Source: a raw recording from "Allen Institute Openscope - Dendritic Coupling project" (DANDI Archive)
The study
Awake, head-fixed mice, free to run on a wheel, watch a screen while a dual-beam two-photon mesoscope records two depths of visual cortex at once. Mice were habituated to Gabor-patch sequences and natural movies whose patterns were violated in later sessions. The study asks whether coupling between apical dendrites and cell bodies depends on how well visual input matches predictions.

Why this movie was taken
It is one unselected excerpt of many recordings and may be uneventful. Female mouse 641331 (Rbp4-Cre;Camk2a-tTA;Ai93, 162 days old), primary visual cortex. GCaMP6f in layer 5 pyramidal neurons brightens as calcium rises with activity. Left: nominal depth 20 µm, aimed at apical dendrites. Right: 365 µm, aimed at cell bodies. Bright cells can ghost at the same spot in the other panel. Blank screen 0 to 9.8 s, then Gabor sequences without violations (four 0.3 s images, 0.3 s blank, every 1.5 s) to 39.6 s. The mouse is almost still (2 s means at most 2 cm/s, around 10 to 14 s and 24 to 26 s). Recorded at 6.8 Hz, two raw frames averaged per frame (about 0.3 s), plus a 3-frame running mean and spatial smoothing, so fast events are blurred. Motion-corrected by the authors; fixed contrast, set separately per panel; scale not recorded.

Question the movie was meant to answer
Does fluorescence in either plane change over time, where, and does any change relate to the start or rhythm of the Gabor sequences or to activity in the other plane?

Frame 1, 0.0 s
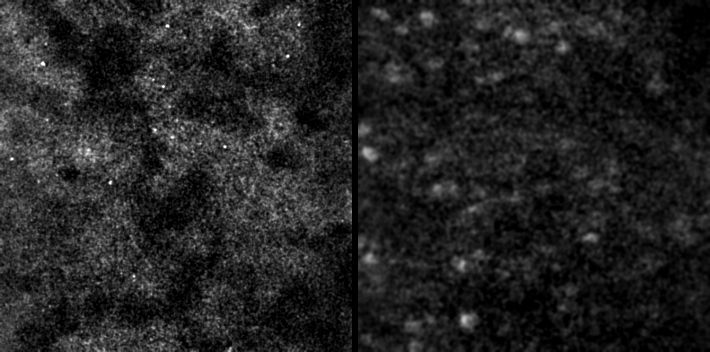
The system is the layer 5 pyramidal neuron of mouse primary visual cortex, whose apical dendrite climbs to the cortical surface and branches there into a tuft. From other work, feedforward input mostly reaches the basal and perisomatic dendrites, while feedback that may carry predictions arrives on the tuft. Tuft calcium spikes can drive bursts at the cell body, and somatic spikes can travel back up. GCaMP6f reports the calcium that enters during these events. The experiment asks how tightly the two compartments are coupled as Gabor sequences become predictable.

The mouse is now viewing a blank screen, so any activity is spontaneous. In the deep plane, a dozen or so cell bodies stand out as soft round spots, and one thin process, probably a dendrite, runs between them. The close-up region is mostly dim, with a few faint bodies, as expected if most cells are quiet, out of focus or weakly labelled. The superficial plane shows a diffuse mesh, probably many unresolved tuft branches, with dark gaps that may be blood vessels; its sharp points could be small dendritic structures or detector noise. One frame cannot separate high calcium from strong indicator expression, so these bright somata are a baseline rather than proof of firing.

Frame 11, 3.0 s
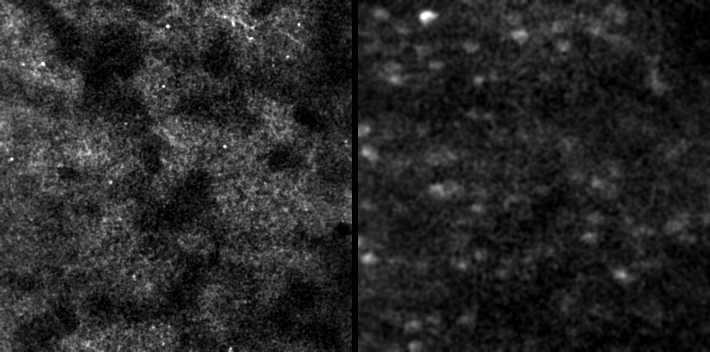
Individual layer 5 neurons are firing spontaneously at different times while the screen is still blank. One soma near the edge of the deep plane brightens sharply by 2.4 s and remains the brightest cell at 3.0 s, so it probably fired a burst that drove calcium in through voltage-gated channels. A second soma, in the close-up, rises from near background at 2.4 s to a clear spot at 3.0 s. Another cell, bright at the start, had dimmed within about 0.6 s, as expected when calcium is cleared after spiking. The thin process faded over the same time, so part of that first pattern was activity rather than a fixed baseline.

In the superficial plane, a few branched segments, probably apical tuft dendrites, become clearer and are brightest at 3.0 s. They do not lie at the active somata's matching spots, so ghosting from those cells is unlikely. The overlap with somatic firing may be chance, since no trunk links them.

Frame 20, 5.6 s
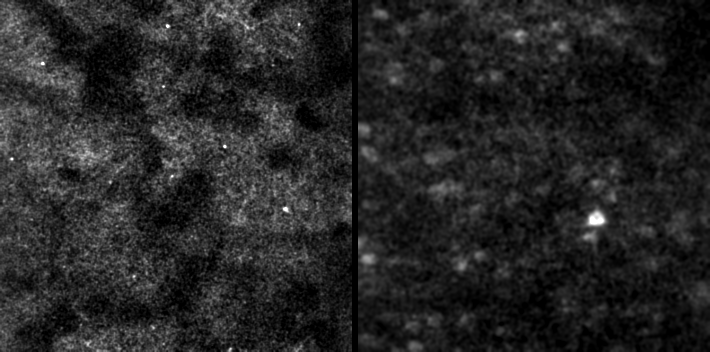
Spontaneous firing passes to another layer 5 neuron while the two somata active at 3.0 s fall quiet. Both dim within about half a second and are at or approaching background by 4.1 s, as expected when spiking stops and calcium is pumped out. Another soma, barely visible until 4.7 s, is intense by 5.3 s and brighter still at 5.6 s, probably because a strong burst opened its voltage-gated calcium channels. Its slightly darker centre fits an indicator excluded from the nucleus. The cell almost touching it hardly changes, so this is one neuron's activity rather than a local wave or a shift in focus.

The superficial branched segments lose their extra calcium by about 3.5 s, on nearly the same time course as the brightest soma at 3.0 s; afterwards only the resting outline of those branches stays visible. Shared input or tuft–soma coupling therefore remains possible for that event, although one coincidence without a visible trunk cannot show it. A new superficial point appears alongside the latest burst but away from that soma's matching spot, so a ghost is unlikely. It could be a tuft process or detector noise; the blank screen rules out a Gabor response.

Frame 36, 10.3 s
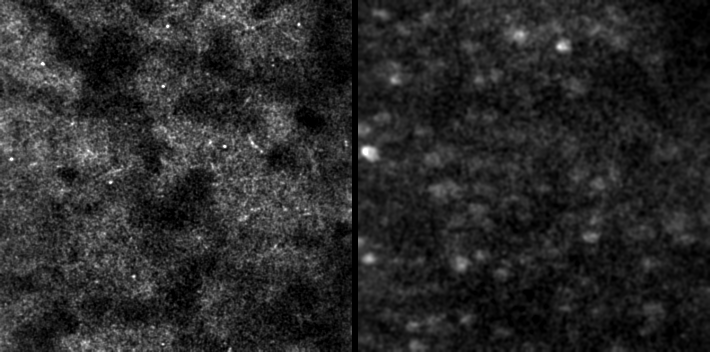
Layer 5 activity falls to a lull before the Gabors, then returns in both planes around stimulus onset. The neuron that burst at 5.6 s clears its calcium over about two seconds, dimming at 6.5 s and nearly reaching background by 8.0 s, while its close neighbour stays steady. Another soma, near the edge of the deep plane, flares at 6.5 s and fades by 8.0 s. The superficial point from 5.6 s is already gone at 6.5 s, outlasted by the soma, so it gives little evidence of coupling.

By 10.3 s, about half a second after the Gabors began, two separated somata are bright and several short, scattered superficial segments have appeared, probably tuft dendrites. None matches the active somata's spots, so ghosting is unlikely. Visual drive could recruit both compartments, but slight movement begins around then, spontaneous bursts look similar, and a single onset cannot separate these. Most somata barely change, so any response is sparse.

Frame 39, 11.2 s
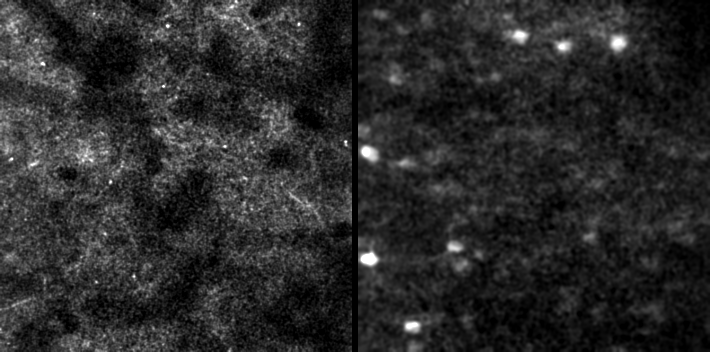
A small, scattered group of layer 5 neurons becomes active together during the first Gabor sequence, a broader event than the single-cell bursts seen on the blank screen. The two somata bright at 10.3 s stay bright. Another soma strengthens at 10.6 s, and its neighbour two cells along climbs steadily to 11.2 s, probably through repeated spiking. By 10.9 to 11.2 s three more have brightened, two of them from near background, while nearby cells hardly change. This argues against a focus shift and fits selective recruitment by shared input. The diffuse signal of both planes also rises well above its blank-screen level, peaking at about 10.6 to 11.2 s, so many unresolved processes may be active too. The Gabors could drive this, but so could slight movement or arousal, and the running mean blurs exact timing.

In the superficial plane, the short segments of 10.3 s are brightest together near 10.6 s and are fading by 11.2 s. Two thin, line-like segments, probably tuft dendrites, appear by 10.9 s. Neither overlies an active soma. Their timing fits tuft–soma coupling or shared input, but no trunk shows which cells they belong to.

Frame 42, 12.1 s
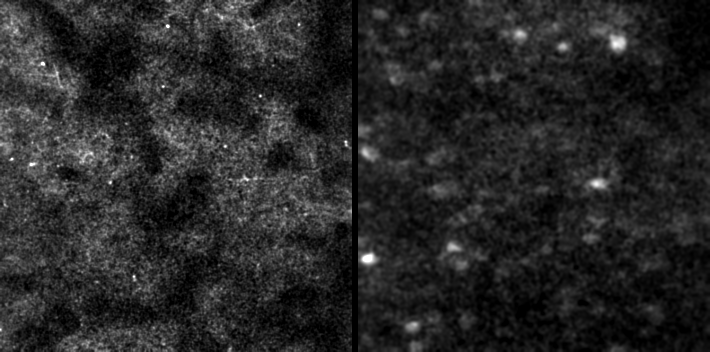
The group of layer 5 neurons recruited during the first Gabor sequence mostly falls back as the second begins (about 11.3 s), so calcium clearance now outpaces new spiking. One soma fades sharply by 11.5 s and others dim gradually, while two stay bright, probably still firing. The second sequence has not visibly re-excited the group, which could reflect adaptation, an onset response or chance. Slight movement spans this period too, so steady movement drive alone explains the fading poorly.

A different deep cell body, at rest until 11.8 s, is bright at 12.1 s. In the superficial plane, the earlier two segments lose strength at different times and a thin, line-like one, probably a tuft dendrite, lies at nearly the same spot as that soma. It is already clear by 11.2 to 11.5 s, peaks at 11.8 s and is dimming at 12.1 s, just as the soma lights up. A ghost would follow the soma, so crosstalk does not explain it. The dendrite leads by about 0.9 s, more than smoothing would create and long for spike-driven coupling, so the two may be different neurons or receive input in turn. Another short superficial segment, clear at 12.1 s, has no matching soma.

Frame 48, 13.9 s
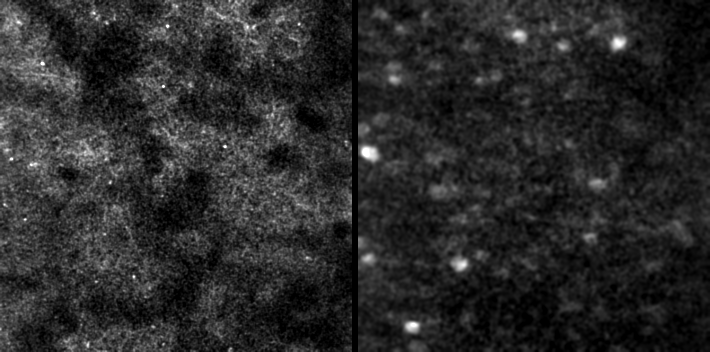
Activity passes through single layer 5 neurons and then returns to several at once late in the third Gabor sequence (from about 12.8 s). The soma that lit up at 12.1 s peaks near 12.7 s, then clears its calcium by 13.9 s. Another is clear, with a darker centre, only from 12.4 to 13.3 s. By 13.9 s four well-separated somata have brightened, mostly since 13.3 s. One, after dimming, recovers, and another touches a cell that faded, so this is selective firing rather than a focus shift. The timing within the sequence roughly resembles the first sequence's broader event, suggesting drive by later images, but two partial repeats do not establish a rhythm.

In the superficial plane, the segment beside the 12.1 s soma's spot has mostly faded by 12.7 s, when that soma peaks. Its calcium therefore rose and fell about 0.9 s ahead of the soma's, which opposes sustained tuft–soma coupling in this pair. A faint new segment, probably dendritic, appears by 13.6 s near a modestly brightening soma's spot, so ghosting remains possible there.

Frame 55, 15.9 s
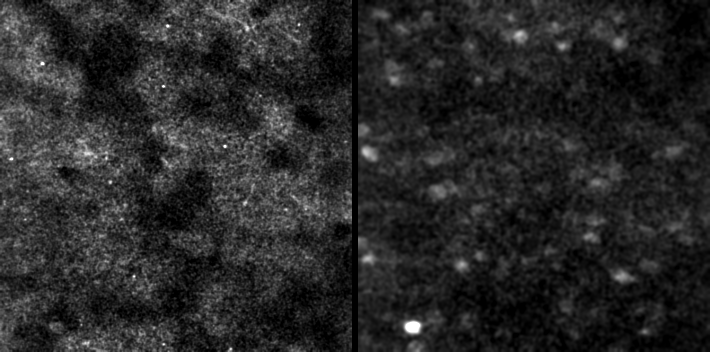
Apical tuft dendrites become strongly active near the start of the fourth Gabor sequence (about 14.3 s), while the bright somatic group of 13.9 s hands over to other, dimmer cells. One long, thin dendrite is faint at 14.2 s, bright at 14.5 to 15.1 s and nearly gone by 15.6 s. Distant branched segments brighten and fade with it, as expected for brief calcium entry from local spikes, back-propagating spikes or synaptic input. Shared feedback or stimulus drive could recruit them together, but one event cannot separate these.

In the deep plane, at least six dim, scattered bodies rise over the same 14.5 to 15.1 s and then fall, so tuft and somatic calcium increase together here. They brighten more than their matching superficial spots, so they are not ghosts of the tuft. One brighter soma near the long dendrite climbs from 13.9 s, about half a second before it, and peaks at 14.5 s. If they belong together, that order fits back-propagation better than a tuft event driving the soma, but no trunk links them.

Another soma dims by about 15.1 s, then fires again and is brightest at 15.9 s, while a second brightens modestly from 15.6 s. The bright group does not return late in this sequence, weakening a fixed link to later images.

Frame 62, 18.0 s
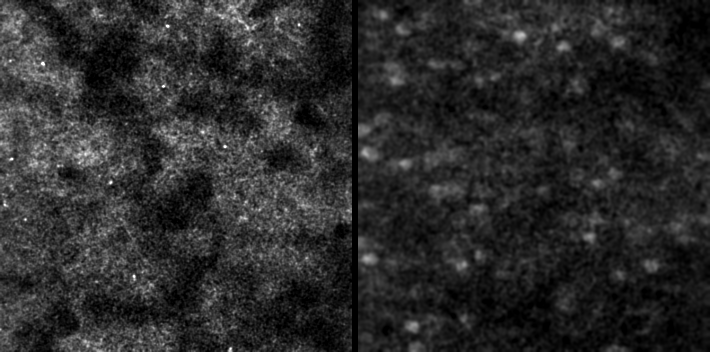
A second tuft event occurs in the superficial plane while layer 5 firing passes between a few cells. A long, thin tuft dendrite appears by 16.5 s, is clearest at 16.8 to 17.1 s and has almost vanished by 17.7 s, so calcium probably rose along much of this branch. A short segment near a probable vessel rises and falls with it, so the two may be branches of one tuft or share input. They peak around the end of the fifth sequence, whereas the earlier tuft event came near the start of the fourth and in other branches, which weakens a fixed link to sequence onset.

The soma brightest at 15.9 s is fading by 16.5 s and faint by 17.4 s, so calcium clearance has overtaken its burst. Of two neighbouring somata, one dims as the other rises, peaking near 17.1 s and declining after 17.4 s, so they are firing independently. That peak coincides with the dendrite's, away from its matching spot, so ghosting is unlikely. Tuft–soma coupling or shared input is possible, but no trunk links them.

The sixth sequence (about 17.3 s) evokes no group of bright somata by 18.0 s, when just one small soma has newly brightened. The diffuse superficial signal is rising, however, and a separate tuft segment is already clear.

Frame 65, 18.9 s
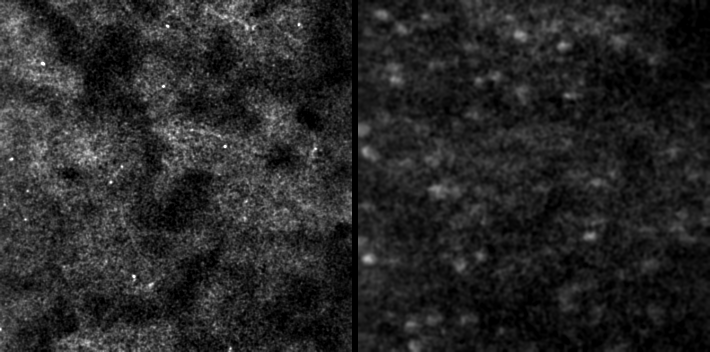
The tuft dendrite that fired at 17.1 s fires again late in the sixth sequence, together with its short companion segment beside a probable vessel. Both rise from 18.0 s, are clear at 18.3 to 18.6 s and still visible at 18.9 s, about 1.5 s after their last bout. Repeated calcium entry into the same two pieces suggests one tuft or a shared input. The interval matches the Gabor cycle, but two bouts do not establish a rhythm. Several other superficial segments, and the diffuse signal, peak at about 18.0 to 18.3 s and then fade.

In the deep plane, at least four scattered somata dim mainly between 18.3 and 18.6 s, probably through calcium clearance. One soma stays bright, and a small elongated structure, perhaps a dendrite, appears by 18.6 s. Most of both planes therefore quietens together, and only a few branches outlast it, rather than tuft and soma acting in opposition. Dark gaps emerging in the deep plane match superficial vessel-like gaps, so crosstalk or a common change in brightness could contribute. The seventh sequence has only just begun (about 18.8 s), too recently to judge its response.

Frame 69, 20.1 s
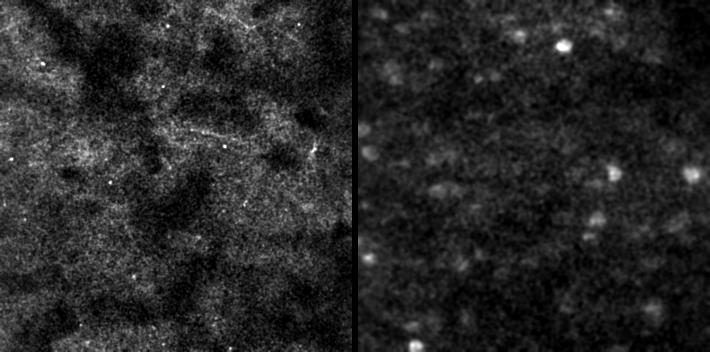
Scattered layer 5 neurons become active together late in the seventh Gabor sequence, ending the somatic lull. A soma near the deep plane's edge and a dim one near its upper border rise first, from about 19.5 s. By 19.8 s several others are brightening, and at 20.1 s four widely separated cells are bright, probably because bursts are driving calcium in faster than it is cleared. Neighbouring cells stay dim, so sparse recruitment fits better than a tissue shift. Broader events also came late in the first and third sequences, so later images may drive these cells, but the skipped sequences between argue against a strict rhythm. No running is reported here, making locomotion a less likely cause than before.

The long tuft dendrite and its short companion dim at about 19.2 s, then fire a third time from 19.5 to 20.1 s. These two pieces have now been active late in three consecutive sequences, about 1.5 s apart, so this one tuft may be following the Gabor cycle. Neither overlies a bright soma, so ghosting is unlikely. No soma repeats all three bouts, so its parent cell is probably outside the visible deep plane or too dim. Tuft input could have helped recruit the somata, but with no trunks visible, shared input is equally plausible.

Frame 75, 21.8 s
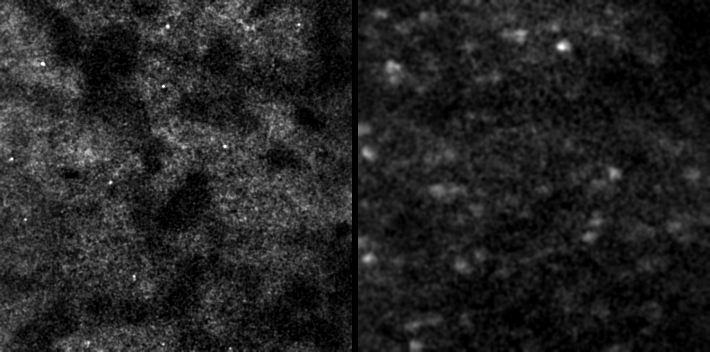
The late-seventh-sequence recruitment of layer 5 neurons breaks up during the eighth (from about 20.3 s), as each cell stops firing at its own time. The soma nearest the plane's edge is already dimming by 20.7 s, when two others are brightest. One of these is faint by 21.8 s, while the other stays clear, probably because it fired more or carries more indicator. Staggered peaks and gradual declines fit separate bursts followed by calcium clearance. No comparably broad event follows late in the eighth sequence: one soma rises moderately from about 21.0 s and another only by 21.8 s, again arguing against a strict sequence-locked response.

In the superficial plane, the short tuft segment has gone by 20.4 s and the long dendrite by 20.7 s, both outlasted by somata. Separate branched segments, probably tuft, peak around 20.4 to 20.7 s and then fade, overlapping the two somatic peaks; shared input or coupling is possible. A faint patch beside them matches the brightest soma's spot and timing, so it is probably a ghost.

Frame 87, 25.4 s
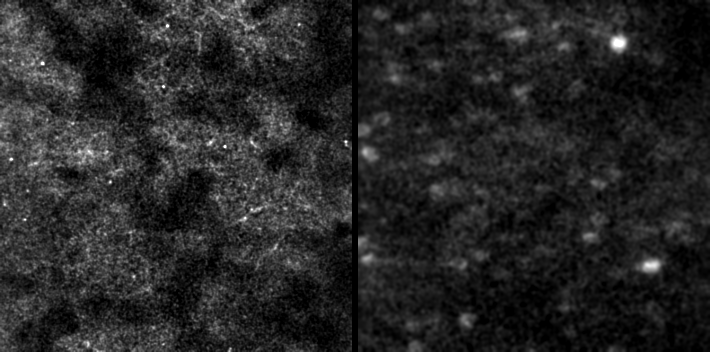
Apical tuft and somatic activity surge together about half a second into the eleventh Gabor sequence (from about 24.8 s), after a quieter stretch in which layer 5 cells fired mostly in turn. One soma brightens by 22.4 s and dims by 23.0 s, as another rises near the upper edge; a third is clear by 23.6 s. These last two dim by 24.8 s, then become intense by 25.4 s, as fresh bursts probably add calcium faster than it is cleared. Other somata brighten modestly, but most stay dim. The short segment that fired with the long dendrite at 17 to 20 s flares without it near 24.2 s.

In the superficial plane, many short, separate segments, probably tuft dendrites, become clear between 24.8 and 25.4 s, away from the bright somata's matching spots, so ghosting is unlikely. Several are the same segments that appeared together at 10.3 s, half a second after the first onset. They may therefore be branches of one wide tuft, or tufts sharing an input. However, the ninth and tenth sequences evoked nothing comparable, and slight movement returns around 24 to 26 s, as near the first onset, so movement-linked arousal is now a stronger alternative to Gabor timing.

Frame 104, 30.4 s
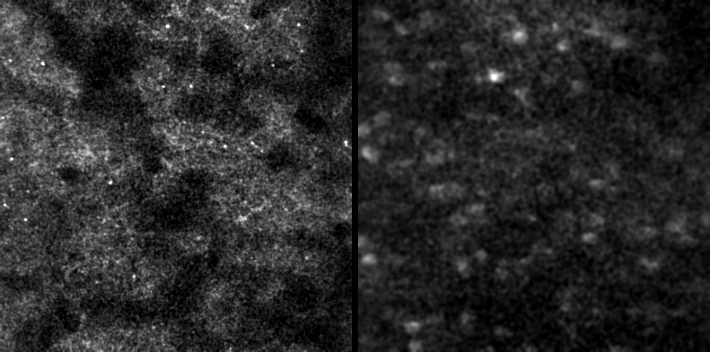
The surge breaks up as one tuft dendrite flares, layer 5 somata return to firing in turn, and the earlier set of tuft segments then activates again. A long superficial dendrite, at rest at 25.4 s, is intense along its length at 26.3 to 26.6 s and gone by 27.2 s, probably from a dendritic spike or back-propagating burst. A deep cell body near its matching position, dim until then, rises with it and peaks at 26.6 s. Its round shape and offset argue against a ghost, making it the best candidate parent here, though one shared event without a visible trunk is weak proof. The brightest soma, also nearby, had already peaked at about 25.7 s.

That soma then dims until 28.6 s, while the other strongly active soma partly fades, fires again by 27.2 s and declines after 27.8 s. Three more somata follow: one is clear at 28.6 to 29.5 s, another is bright at 29.5 s, and a third is bright at 30.4 s while its close neighbour stays dim. From about 29.8 s the tuft segments of 10.3 and 25.4 s brighten together once more, as strongly as before by 30.4 s, late in the fourteenth sequence. Three dim deep bodies rise with them; two did so in the last surge too. No movement is reported here, so movement is not required for this tuft event, and most bright somata do not join it.

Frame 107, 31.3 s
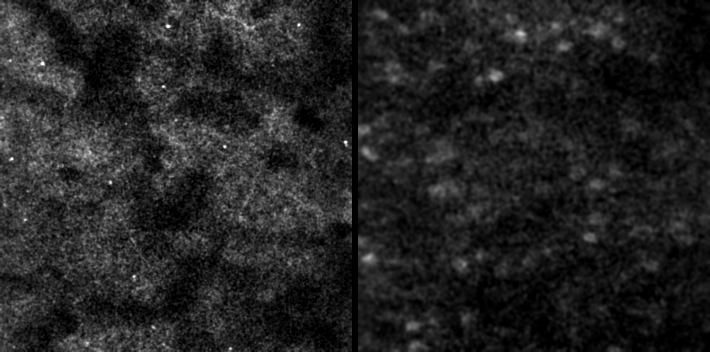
The repeated tuft event ends and layer 5 activity subsides in both planes, and the fifteenth Gabor sequence (from about 30.8 s) recruits no new group by 31.3 s. The soma that lit up at 30.4 s stays bright to 31.0 s, then drops sharply, while the dim cell touching it barely changes, so this is one neuron falling quiet rather than a focus shift. Its apparent plateau may be a single brief burst, since the running mean can spread one bright frame over three. A small branched deep structure close to it fades earlier and is gone by 31.0 s. It rises and falls with the tuft segments rather than with this soma, so it probably belongs to another cell.

In the superficial plane, the separate tuft segments active at 30.4 s lose their calcium between 30.7 and 31.3 s, one of them more slowly than the rest, while a fine branched one remains faintly visible at its resting level. Their decline roughly accompanies the soma's drop. However, this soma was silent when the same segments fired at 10.3 and 25.4 s, so it is unlikely to be their parent.

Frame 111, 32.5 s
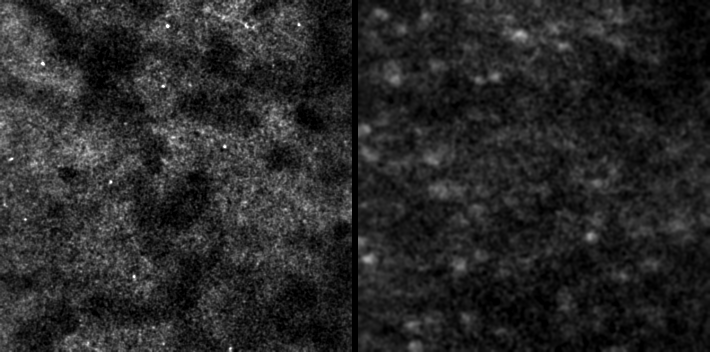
Layer 5 cell bodies stay in a lull while one apical tuft dendrite becomes active. In the superficial plane, the long, thin dendrite that fired repeatedly from 17 to 20 s is barely visible at 31.3 s, clear along much of its length from 31.6 to 32.2 s, and faint again at 32.5 s. Calcium therefore probably rose along this branch, through a local spike, synaptic input or a back-propagating burst. Its short companion segment joins only weakly. No bright soma lies at its matching deep spots, so ghosting is unlikely. A separate branched segment stays near its resting brightness, so only part of the plane's tuft is active.

In the deep plane, the soma that dropped at 31.3 s keeps dimming until about 31.9 s and settles near its touching neighbour's level, fitting the tail of calcium clearance. No group is recruited. The dendrite is active late in the fifteenth sequence, as it was late in the fifth to seventh, but it skipped most sequences between. In other awake V1 recordings almost every tuft event also appeared in the parent soma (PMC6974354), so its parent cell probably lies outside this plane.

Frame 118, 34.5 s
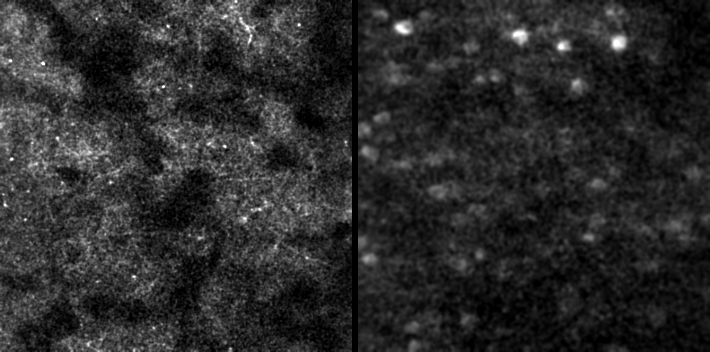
A coordinated surge of apical tuft and cell-body activity ends the lull, building over the first 0.7 s of the seventeenth Gabor sequence (from about 33.8 s). First, late in the sixteenth sequence, one layer 5 soma becomes intense from 33.1 to 33.7 s while another near the plane's edge and a third rise more weakly; the first two also fired together at 20.4 s. They dim as calcium is cleared. As they decline, a neighbour strengthens from 34.2 s, and by 34.5 s it and two other separated somata are bright, while a dimmer cell has risen from near background. Most cells stay dim, so recruitment is again selective.

In the superficial plane, the tuft segments active together at 10.3, 25.4 and 30.4 s brighten again from 34.2 to 34.5 s. The dimmer soma and two other faint bodies rise with them, as at 30.4 s, so these are the most consistent tuft–soma partners so far, away from the segments' matching spots. A branched dendrite brightens too, near an active soma's spot, but its shape argues against a ghost. Shared input would also explain the overlap. No movement is reported here, so running is not required, although arousal was not measured. Most sequences evoked nothing similar, so Gabor timing alone remains insufficient.

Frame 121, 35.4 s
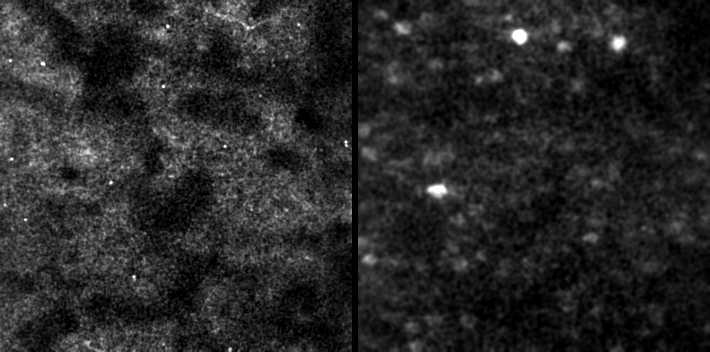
The tuft–soma surge comes apart late in the seventeenth Gabor sequence: the probable apical tuft branches lose their calcium signal while a few layer 5 somata keep firing or start to. The soma that had strengthened as its neighbour declined stays intense from 34.8 to 35.4 s, so it probably continues bursting. Another, a dim ring at 34.8 s, is intense by 35.1 s, around the sequence's end; this sharp rise fits a single burst. Meanwhile the earlier lone burster and two members of the surge group dim by 35.4 s, so the cells follow separate time courses.

In the superficial plane, most of the recurring segments are fading by 35.1 s and near rest by 35.4 s, and the brightest branched dendrite fades too, leaving a fine V-shaped resting outline. One short segment stays active longer. The dim bodies that rose with the set at 34.5 s decline with it. The late soma has no matching segment, so its burst lacks a visible tuft partner. Faint patches at the most intense somata's matching spots are probably ghosts. The segments fell together after their earlier events too, and the vessel pattern stays steady, so calcium clearance explains this better than a depth shift.

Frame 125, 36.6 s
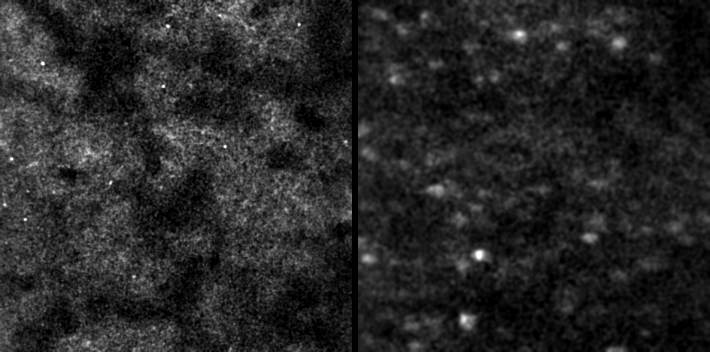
Layer 5 firing passes from the surge cells to new, solitary bursters during the eighteenth Gabor sequence (from about 35.3 s), without another coordinated surge. Two of the three bright surge somata dim progressively as calcium is cleared. The third holds to 35.7 s and drops sharply by 36.0 s, a step that the running mean may exaggerate. Meanwhile a soma near background at 35.4 s rises at 35.7 s, is intense from 36.0 to 36.3 s and then eases slightly, probably after a burst. Another emerges around 36.3 s and is still brightening at 36.6 s. A faint ring-like cell brightens briefly and fades, while the dim body beside the intense soma hardly changes, so recruitment is cell by cell.

In the superficial plane, the V-shaped dendrite is at its resting level, and the long dendrite of 31.6 to 32.2 s shows only a faint rise at 36.0 to 36.6 s, with no clear tuft partner for the new bursts. The vessel pattern stays steady, so the quiet tuft is probably real rather than a loss of focus. Somatic bursts without a tuft signal are expected: in other V1 recordings about 40% of somatic events faded before reaching the tuft (PMC6974354). The patch at the most intense soma's spot fades with it, supporting a ghost.

